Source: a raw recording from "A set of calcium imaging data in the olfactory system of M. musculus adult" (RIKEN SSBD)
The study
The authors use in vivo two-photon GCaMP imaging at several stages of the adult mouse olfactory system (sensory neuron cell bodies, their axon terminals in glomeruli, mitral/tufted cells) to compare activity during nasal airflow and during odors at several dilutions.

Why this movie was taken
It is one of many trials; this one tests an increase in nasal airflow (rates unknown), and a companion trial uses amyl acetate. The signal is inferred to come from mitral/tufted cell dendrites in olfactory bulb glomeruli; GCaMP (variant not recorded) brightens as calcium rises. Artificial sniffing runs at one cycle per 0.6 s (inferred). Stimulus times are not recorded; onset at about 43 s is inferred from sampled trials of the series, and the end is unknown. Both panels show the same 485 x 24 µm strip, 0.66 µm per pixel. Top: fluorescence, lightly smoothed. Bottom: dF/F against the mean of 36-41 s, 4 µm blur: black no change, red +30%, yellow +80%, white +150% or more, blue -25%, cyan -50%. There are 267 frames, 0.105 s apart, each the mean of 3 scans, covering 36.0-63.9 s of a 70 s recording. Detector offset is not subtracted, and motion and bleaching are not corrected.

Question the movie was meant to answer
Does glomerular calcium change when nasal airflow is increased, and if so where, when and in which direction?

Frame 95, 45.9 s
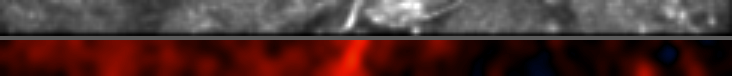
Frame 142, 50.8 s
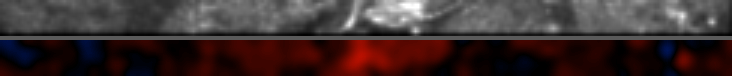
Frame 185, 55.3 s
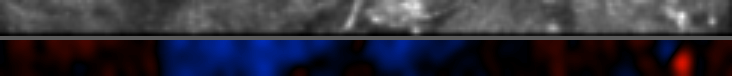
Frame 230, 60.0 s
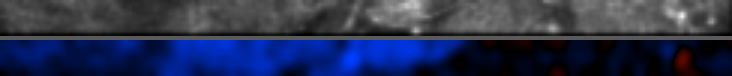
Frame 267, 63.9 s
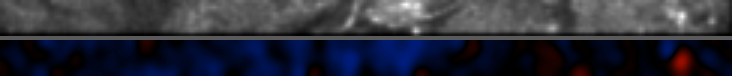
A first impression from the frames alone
Dendrites respond to the airflow change in both directions: a transient rise that fades, then an undershoot where resting sniff drive was strongest. Seen: calcium jumps at about 43.35 s and holds for roughly a second. It is back near baseline by 46.5-47 s, cycles with the sniff, then falls to about -17 to -20% at 55.6-56.4 s in the middle and tuft, and is still about -14% at the end. The left end rose as much as the middle but undershot far less, so the undershoot is not a mirror of the rise. It follows the pre-stimulus rhythm amplitude (about 8% in the middle and tuft, 3% on the left, near zero on the right). Inference: airflow may reset a tonic, sniff-driven calcium level through sensory neuron adaptation or presynaptic inhibition, so the dendrites report flow changes more than flow level. Stimulus end is not recorded; 55-56 s is inferred from the companion trial described in the notes.

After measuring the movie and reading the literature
Dendrites go quiet after extra airflow apparently ends
In one strip of a living mouse's olfactory bulb, zones that pulse with each sniff answered a rise in airflow only briefly, and about 12 seconds later, when the airflow probably ended, their calcium and sniff pulse dropped for seconds, while a neighbouring zone that had risen as much barely dipped.

The cause is untested: flow and stimulus end were not recorded, duration did not vary, and there was no axon imaging, red reference, repeat or second animal. What follows rests on one airflow and one odor trial of one strip.

Airflow produces a calcium transient at 43.35-43.46 s, large in the left end, middle, process and tuft (+25 to +46%) and small in the right third. By 46.8-52.8 s the middle and left are near baseline, while the process stays at +12%. At about 55.5 s calcium falls to -16% in the middle and -14% in tuft and process, against -3% on the left. All 20 of 20 bins in the middle, second gap and process+tuft dip by more than 5%, and 0 of 13 on the left and 0 of 16 on the right. In the middle, tuft and process, 13 of 13 later sniff cycles lie below the lowest of 12 pre-stimulus cycles.

Depth follows resting sniff rhythm (Spearman 0.91) more than peak (0.73; 0.30 once rhythm is accounted for). The odor trial gives 0.96 and 0.21, and dropping any zone or using the gray panel changes little. But these are about four zones, and within zones of the airflow trial the relation is weak on the left, in the middle and on the right.

The rhythm itself falls after offset in the middle (6.0 to 2.4), tuft and process, and partly recovers; the left rhythm is spared. That suggests sniffing continued and sniff-driven input lost effect. Evidence against a simple gain change is also present. The ripple keeps its size during raised flow and its phase shifts by about 25-30 degrees in the middle; the left ripple is not spared after odor; the dip is deeper after the stronger odor response; and the middle begins falling at 53 s. Pre-stimulus decline is weakly linked with rhythm as well (0.35, 0.54). A drop in resting flow, offset inhibition, and a floor effect remain open.

Motion is about 0.1 µm and the adjacent right third shows no dip, so bleaching or defocus is unlikely. Averaging, blur and lack of offset subtraction could change sizes and blur borders, not create the zone contrast. Recovery after 63.9 s is not seen.

The probable source paper was not read; its figures may plot this trial. The nearest opened work (PMC13066794) reports inverted aftereffects of odor in mouse bulb output. What may be new is an airflow aftereffect graded across zones by resting sniff drive. Decisive tests: sensory axon imaging, logged flow, and varied duration over many glomeruli.

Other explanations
1. Floor effect: only tonically driven zones can dip. For: fits the zone map in 2 of 2 trials. It does not say why the level falls, and can coexist with any cause. 0.5 as the reason for the spatial pattern. Test needed: independent measure of tonic calcium (stop sniffing). Not available.

2. Offset or lateral inhibition, centrifugal input, or intrinsic afterhyperpolarisation. For: follows apparent offset, lasts over 8 s, deeper after the larger odor response. Against simple activity-dependent forms: left +26% then -3%; right2 +93% then -3.5%. 0.25. Needs axon imaging.

3. Resting sniff flow itself drops after offset (valve or pump). For: mean and ripple fall together, flow not recorded. Against: left ripple spared in the airflow trial, and process keeps about half its ripple; but the left was not spared in the odor trial. 0.2.

4. Slow baseline decline, or a baseline raised by sniffing begun before the excerpt. For: pre-stimulus slope in the middle -0.56%/s and its link with rhythm (0.35, 0.54). Against: plateau returns to +0.2% and the main drop takes about 1 s. 0.07 as the main cause; could enlarge the dip.

5. Fixed-time event independent of stimulus duration. Cannot be tested: both trials appear to share one duration. 0.1.

6. Bleaching, drift, defocus. Against: shift about 0.1 µm, no dip in the right third, ripple also changes. 0.03.

7. Blood flow or absorption. Against: sharp zone borders, 14-25% size, ripple loss. 0.03.

8. Odor inhibition of receptors: cannot explain the airflow trial if its air was clean, which the record does not prove.
(Rivals overlap, so these do not sum to one.)

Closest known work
Nearest opened: PMC13066794 (passages). After odor, mouse mitral/tufted glomerular population activity is anticorrelated with that during odor, for seconds. Same: inverted aftereffect in bulb output. Left as new: an aftereffect of airflow, mapped by resting sniff rhythm more than by response size, with loss of the ripple.

PMC3027679 (passages): in rat, deodorized airflow makes mitral/tufted firing follow respiration and low flow lowers spontaneous firing. Same: airflow alone drives rhythmic output. Differs: separate flow conditions; no aftereffect in the passages.

PMC13116878 (passages): glomeruli have an uneven, stable basal calcium map, lowered by plugging the nostril. Same: tonic airflow-dependent level. Differs: minutes, no flow step.

PMC8059884 (passages): suppressive mitral/tufted calcium usually accompanies reduced glutamate input, with adaptation of sensory input one possible cause. Odor, not flow.

PMC4585128 (passages): 30 s of odor reduces later glomerular responses for minutes, attributed in its title to reduced peripheral input.

PMC12506969 (passages): the bulb detects airflow; imaging of inhibitory neurons.

PMC7335155 (passages), PMC5719977 (no match): nothing relevant found. PMC6597857: not opened. PMC6596515, tried as an airflow paper: not in the open collection.

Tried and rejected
Could the processing have made it? Averaging 3 scans leaves about 5.7 frames per sniff cycle, enough for the ripple; it cannot create a mean drop. The 4 µm blur mixes neighbours at zone borders, so bins are not independent. dF/F with no offset subtraction shrinks changes differently by brightness, but the gray panel at three trial offsets gives the same relation (0.90-0.96), as does dividing by peak (0.87, 0.97). The gray panel is clipped and its true offset unknown, so absolute percentages are uncertain: it reads -21% for the middle where colour reads -15%. The excerpt hides everything before 36 s and after 63.9 s, so baseline stability and full recovery are not known. A narrow strip gives no whole-glomerulus outlines.

Rejected: motion, defocus, saturation, repeated frames. Undershoot as a mirror of the peak across zones. One zone alone driving the correlation.
Narrowed: my earlier wording that depth does not follow response size; true across zones, but between trials depth is larger after the stronger odor response. The relation within zones is not supported in the airflow trial.
A check failed on formatting and was rerun as 13; a check returned nothing as searches had run out.

